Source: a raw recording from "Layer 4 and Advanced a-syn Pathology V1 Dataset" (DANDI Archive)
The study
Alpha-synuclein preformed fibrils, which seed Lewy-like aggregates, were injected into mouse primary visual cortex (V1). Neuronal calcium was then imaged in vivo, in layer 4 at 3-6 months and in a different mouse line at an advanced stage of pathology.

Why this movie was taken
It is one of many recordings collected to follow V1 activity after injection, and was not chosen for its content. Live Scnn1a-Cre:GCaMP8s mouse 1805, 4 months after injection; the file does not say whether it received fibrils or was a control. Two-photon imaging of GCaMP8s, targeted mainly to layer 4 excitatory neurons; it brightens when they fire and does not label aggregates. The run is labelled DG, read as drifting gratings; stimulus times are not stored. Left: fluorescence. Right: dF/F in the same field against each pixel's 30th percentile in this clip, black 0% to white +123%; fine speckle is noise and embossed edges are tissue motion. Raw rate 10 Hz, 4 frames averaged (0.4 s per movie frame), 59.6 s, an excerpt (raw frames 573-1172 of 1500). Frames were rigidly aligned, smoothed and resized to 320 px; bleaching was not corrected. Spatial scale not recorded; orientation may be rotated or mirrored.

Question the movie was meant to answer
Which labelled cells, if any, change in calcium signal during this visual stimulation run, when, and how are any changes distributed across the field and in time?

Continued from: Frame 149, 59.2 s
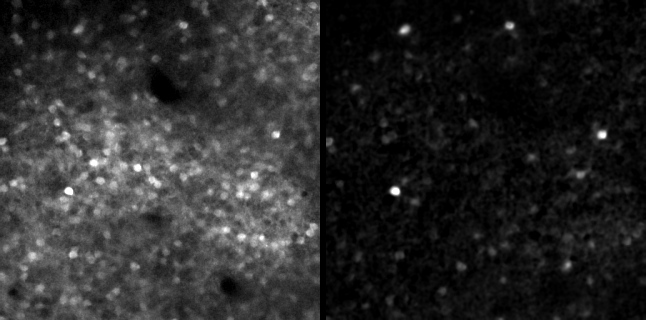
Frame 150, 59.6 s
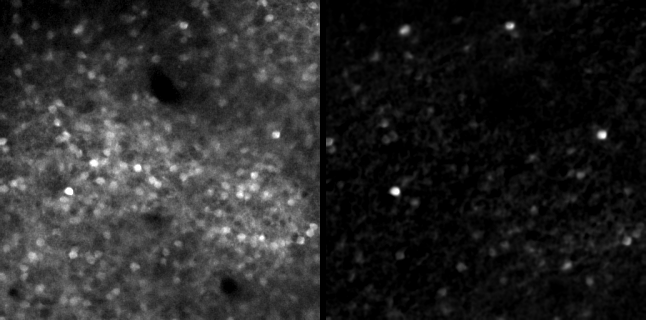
Layer 4 ends the clip with strong firing still confined to a few scattered neurons, their membership barely changed. The bursting band neuron and the soma beyond the band stay near the top of the dF/F range, so both are probably still spiking. Of the two sparse-side somata, the longer-active one weakens further while the one that jumped at 59.2 s holds its signal, so that onset lasted at least two frames.

Near the band's far end, a soma flanked by short processes at 59.2 s loses about a third of its signal, and the processes largely fade with it, as calcium clearance after a brief burst would produce. Another soma toward the nearby margin strengthens instead, though one frame cannot show a lasting burst. Neuropil keeps sinking, so no broad wave accompanies these changes.

Across the minute, selective bursts alternated with wider recruitment in changing sets of neurons, and neuropil rose and fell with the number of active somata. Without stimulus times, these cannot be assigned to gratings or spontaneous drive, and nothing here reveals whether synuclein pathology is present.

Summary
Layer 4 excitatory neurons receive thalamic visual input and pass it on, largely to layer 2/3. When they spike, calcium enters and GCaMP8s brightens, then dims as calcium is cleared. Over this minute, small, changing sets of neurons fired strongly while most stayed near baseline, and broader waves of weaker activity came and went. The largest wave opened the clip, peaking at 1.6 s and fading to a low near 8-9 s. Others came near 18, 22, 30 and 36.4-42.8 s, the last with a dip at 40.4 s, and again at 44.4-46.8 s. Lulls fell near 24.8-25.2, 32.4, 43.6 and 52.8-53.6 s. Neuropil brightened along with the number of active somata, so summed synaptic input and firing probably rose together. Within and between waves, individual neurons burst: a touching trio and a radiating band neuron near 42-45 s, then a compact soma near 46 s. From about 54.4 s one dense-band neuron stayed near the top of the dF/F range to the end, probably by repeated spiking, with a smaller field-wide rise at 57.6 s.

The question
The movie answers this partly. It shows clearly that scattered labelled neurons change their calcium signal, both in the dense band and outside it. Compact somata stand out at 0.0, 36.4, 48.8 and 59.6 s, in largely different sets, and changes last from under a second to several seconds. Broad recruitment is best seen at 1.6, 22.0, 38.8, 41.2 and 46.4 s, with a strong local focus in the band at 44.4 s. The diffuse rise at 50.4-51.2 s is doubtful because focus slipped then; those at 16.4 and 57.6 s survive a check on focus. The movie cannot show which changes the gratings caused, since stimulus times are missing and the waves have no obvious regular spacing. A spontaneous run from another mouse in the dataset shows similar swings, so such waves do not require gratings, and in layer 2/3 of V1 stimulus-independent neuropil fluctuations are coherent over at least 200 µm (PMC5519560). Nothing here reports any effect of synuclein.

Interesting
1. Some neurons return: a soma beyond the band and one on the sparse side are active at both 36.4 and 59.6 s. A repeated grating direction or recurrent spontaneous drive could reactivate them. I am fairly sure of the recurrence, not the cause. Stimulus times, repeated trials and pupil or running records would separate these.

2. The touching trio was active together by 44.4 s, but one neuron outlasted the others, staying at the top of the range through 47.2 s. Neighbours may share input yet differ in excitability or tuning. I am confident of the different durations, though spillover blurs the onsets. Faster imaging with neuropil correction, then targeted patch recording, would test this.

3. Some band somata stay bright in raw fluorescence with little dF/F change. They may have high indicator levels, raised resting calcium or steady firing, which the baseline would hide. The pattern is clear, its cause unknown. Calcium-independent excitation, a co-expressed red marker and targeted electrophysiology could distinguish these; post-mortem phospho-synuclein staining could test a link to aggregates.

